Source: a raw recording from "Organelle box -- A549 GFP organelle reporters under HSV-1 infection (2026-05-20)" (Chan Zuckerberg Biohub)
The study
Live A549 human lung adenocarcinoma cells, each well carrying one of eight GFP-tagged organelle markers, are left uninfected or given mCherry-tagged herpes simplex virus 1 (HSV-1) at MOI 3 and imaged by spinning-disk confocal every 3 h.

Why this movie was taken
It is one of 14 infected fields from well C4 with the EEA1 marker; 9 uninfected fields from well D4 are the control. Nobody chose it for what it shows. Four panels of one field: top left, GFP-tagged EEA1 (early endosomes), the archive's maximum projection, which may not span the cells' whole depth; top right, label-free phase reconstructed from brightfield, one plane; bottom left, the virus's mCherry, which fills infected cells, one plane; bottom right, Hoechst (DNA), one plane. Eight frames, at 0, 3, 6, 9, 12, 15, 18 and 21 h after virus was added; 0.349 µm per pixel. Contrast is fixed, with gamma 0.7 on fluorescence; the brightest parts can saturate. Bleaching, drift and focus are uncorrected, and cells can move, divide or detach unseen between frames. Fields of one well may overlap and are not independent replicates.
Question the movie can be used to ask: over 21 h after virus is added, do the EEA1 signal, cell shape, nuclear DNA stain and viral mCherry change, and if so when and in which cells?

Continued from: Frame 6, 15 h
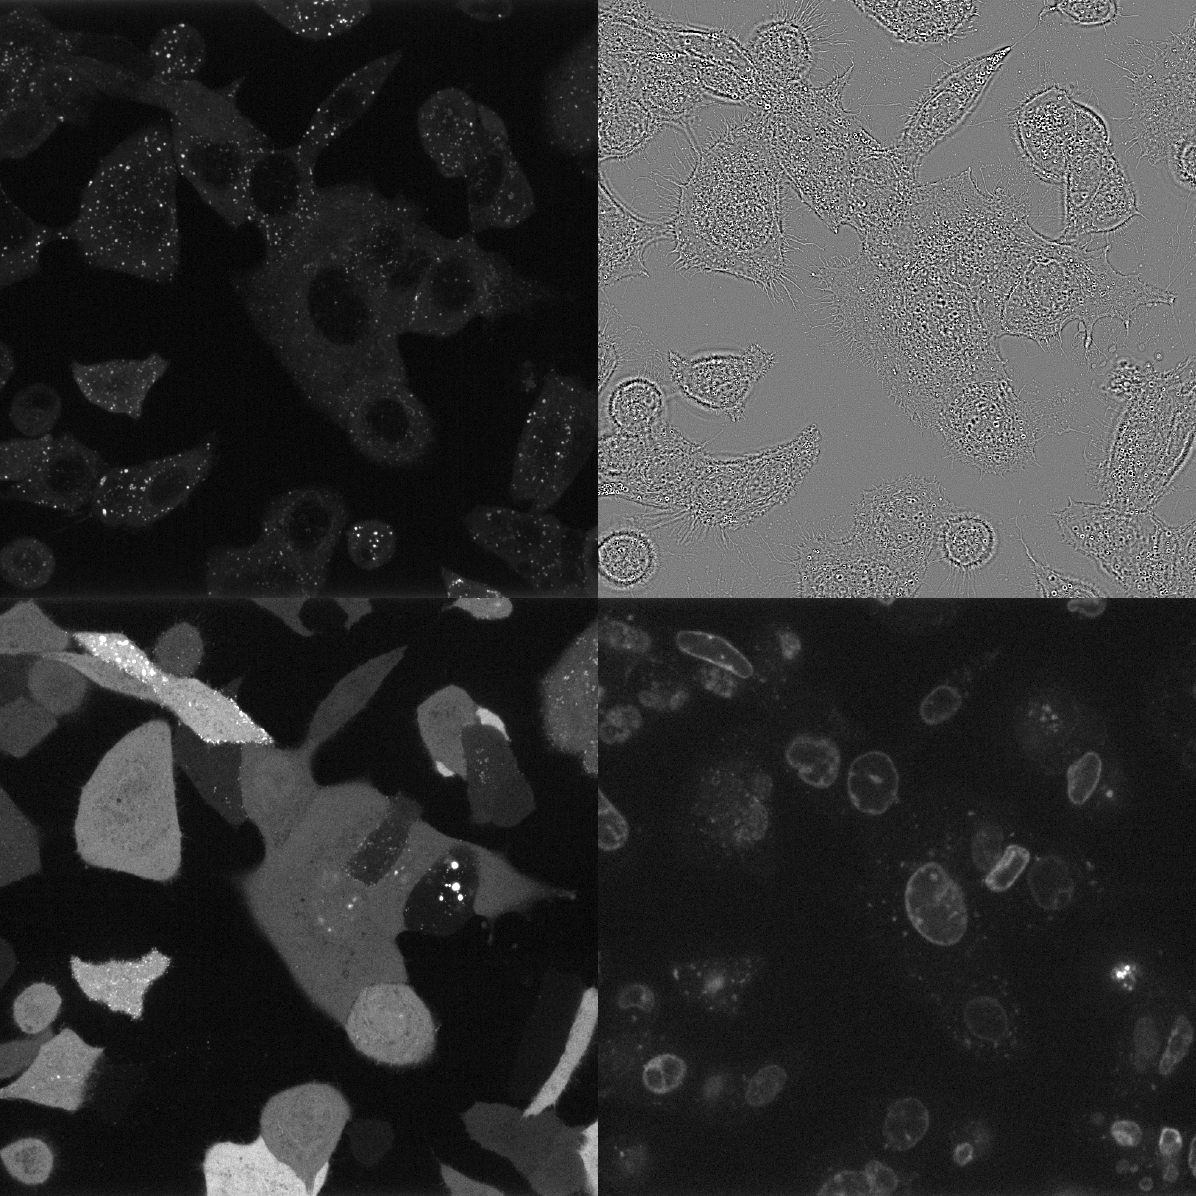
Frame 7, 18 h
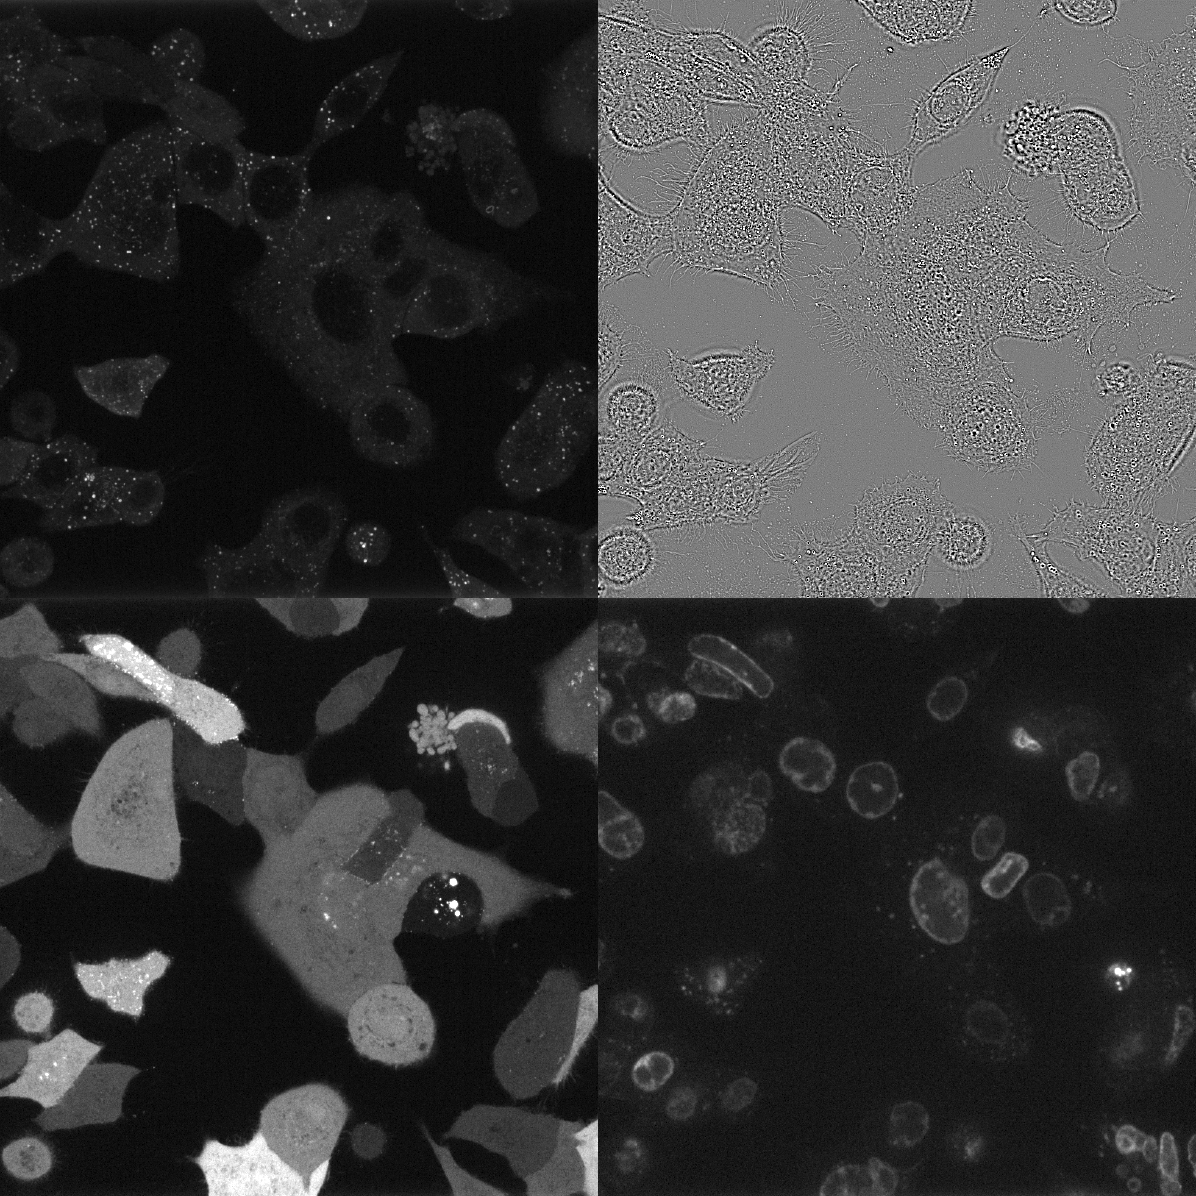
The infection has probably now killed a cell: one of the overlapping pair has fragmented into a cluster of mCherry-filled blebs beside intensely stained, compacted DNA. This resembles apoptosis. The cell that fragmented is the later, dimmer expresser; the early-positive cell persists as a bright crescent. Its DNA lies in one compact mass, so the scattered Hoechst specks at 15 h need not have been nuclear breakup. Discrete EEA1 puncta are largely lost from the blebs, leaving mostly diffuse signal.

Viral expression also reaches late responders. The lower-left cell with large EEA1 clusters, and a large cell near the right edge, go from almost dark to clearly mCherry-positive within 3 h. This delay leaves time for virus from earlier infections to spread, though slow expression from the inoculum remains possible. Both keep endosome puncta, and the first withdraws its process, leaving retraction fibres. Puncta fade further in the early-positive tapered cell, again favouring stage-dependent loss.

mCherry-excluding spaces, probably vacuoles or swollen organelles, now surround the lower compact cell's nucleus and collect centrally in the wedge cell. The mCherry-poor neighbour pulls in its edges and rounds up. Its bright bodies still lie within the nuclear outline, favouring nuclear viral assemblies over uptake.

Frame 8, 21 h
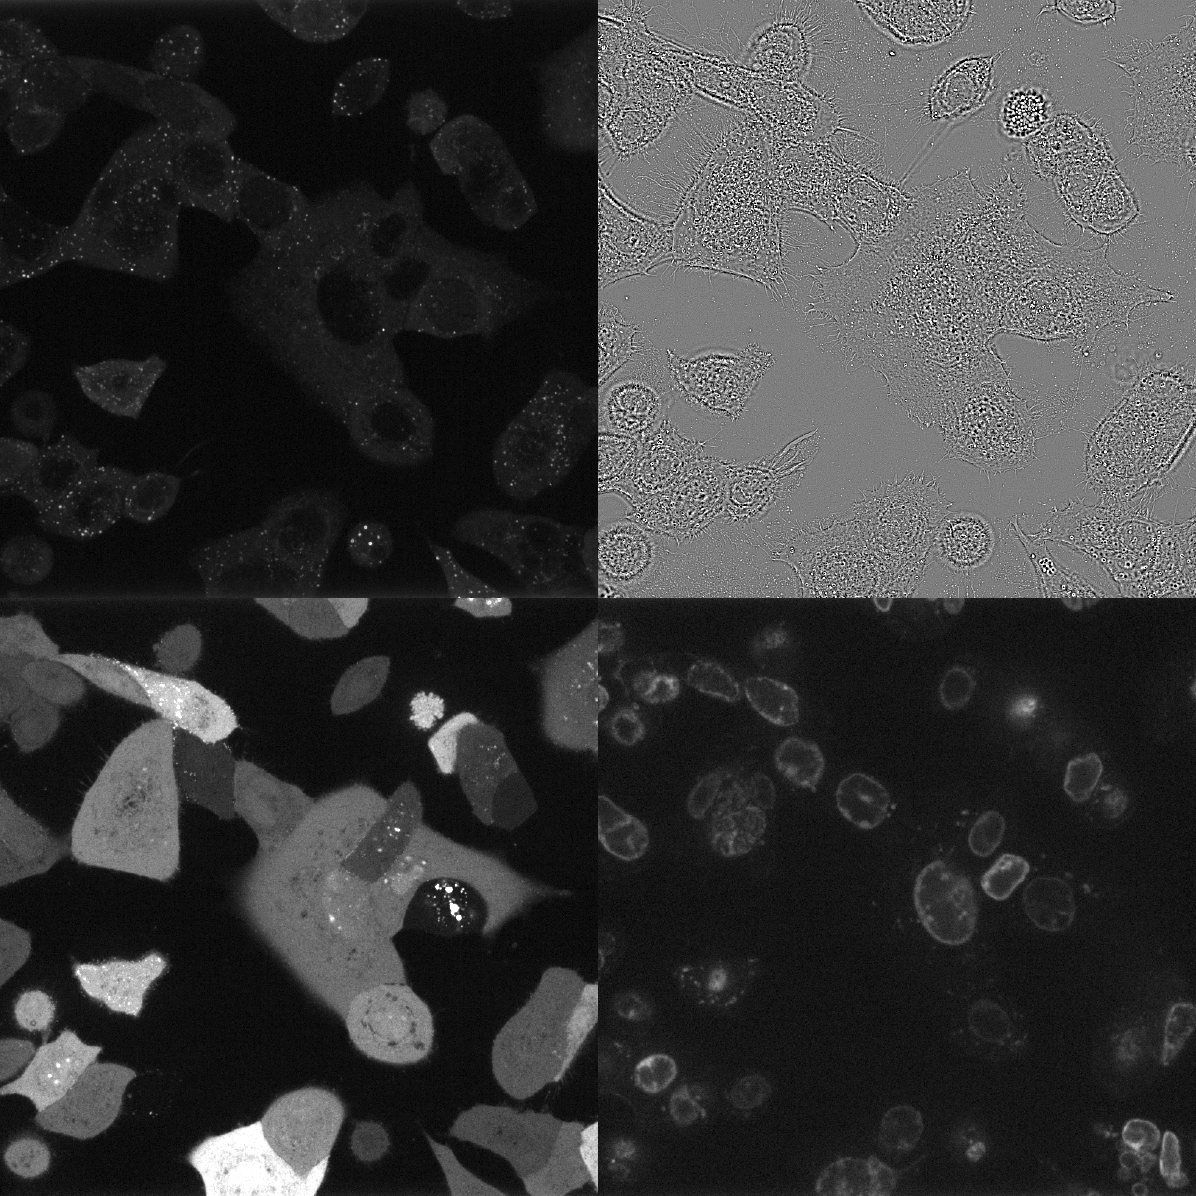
Infection now progresses mostly within cells already expressing virus. The large cell near the right edge, a late responder, brightens further in mCherry and keeps about as many EEA1 puncta, though dimmer, while the early-positive central and lower compact cells remain hazy. This again fits endosome loss late in infection; uninfected fields still hold bright, dense puncta at 21 h, so bleaching does not explain it. The lower-left cell's large EEA1 clusters have become smaller, more scattered puncta, perhaps by fission or altered transport.

The mCherry-excluding spaces around the lower compact cell's nucleus sharpen, and more appear in the central cell, suggesting continuing vacuolation or organelle swelling. The mCherry-poor neighbour gains more bright bodies within its ringed nucleus while its cytoplasm stays dim, further favouring nuclear viral assemblies, though one plane does not prove it.

The spindle cell shortens and leaves a thin retraction fibre toward the chain. The dead cell's blebs draw into a tight ball, and the adjacent bright crescent broadens, probably because the early-positive cell is no longer covered there. Toward the right, a small round body with condensed DNA and no evident mCherry is gone, probably detached.

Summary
Early endosomes carry EEA1, which tethers incoming vesicles before cargo is recycled or degraded. HSV-1 expresses its genes in the nucleus, so mCherry reports expression rather than entry. At 0 h the A549 cells were well spread, with dispersed EEA1 puncta and textured nuclei. By 3 h many had retracted, almost all without visible mCherry; the central cell later respread. A trace of mCherry in three cells at 3 h became clear expression at 6 h, reached much of the field at 9–12 h, and became clear in late responders by 18 h. Chromatin moved to the nuclear rim from about 3–6 h in two early cells and widely by 12 h, probably displaced by viral replication compartments. EEA1 puncta fell in the central cell by 6 h and the lower compact cell by 9 h, and dimmed in the wedge cell by 15 h. One later-expressing cell had fragmented by 18 h. Most others remained attached at 21 h, many strongly expressing virus, some with mCherry-excluding spaces.

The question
The movie, read beside uninfected fields, answers largely yes. mCherry onset is clearest: four interior cells are positive at 6 h, most of the field at 12 h, and the large cell at the right edge late. Cell cover falls from about 73% to 45% of the field, starting by 3 h, while three uninfected fields rise from 60–68% to 80–85%. EEA1 puncta per cell area fall by about 70% and dim, in two other infected fields too, but stay flat in uninfected ones, so bleaching is not the main cause. Timing differs by cell; late-positive cells keep puncta, suggesting stage dependence. In fibroblasts, HSV-1 gathers early endosomes beside the nucleus and later disperses them (PMC7948757); no clear gathering is seen here. Nuclear rims are clear at 6 h in the lower compact cell and widespread at 12–21 h. Hoechst dimming is only partly infection-linked: uninfected nuclei lose about 40% by 21 h, but infected ones lose half by 6 h. Only one infected and one uninfected well are compared.

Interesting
1. The mCherry-poor neighbour's bright bodies all lie within its ringed nucleus from 12 to 21 h and grow several-fold, while its cytoplasm stays dim. Nuclear viral assemblies are likelier than uptake; improperly tagged capsid protein can aggregate in nuclei (PMC3432071), but which protein is tagged here is unknown. Vesicles above or below the nucleus remain possible. Z-stacks with lamin, capsid and lysosome markers would decide.

2. mCherry-excluding spaces ring the lower compact cell's nucleus and dot the central cell at 21 h. They could be swollen endosomes, other organelles or lipid droplets. I am confident they exist; their identity is a guess, and no EEA1 rims are obvious. Lysosome, ER and lipid markers, or electron microscopy, would identify them.

3. The wedge cell shows a lobed nucleus and a second nucleus at 6 h, then a cluster of rimmed lobes at 21 h. This may be nuclear distortion, existing multinucleation coming into focus, cell overlap or fusion. Confidence is low because the nuclei blur at 12–15 h. Frequent z-stacks with nuclear-envelope and membrane labels would separate these.

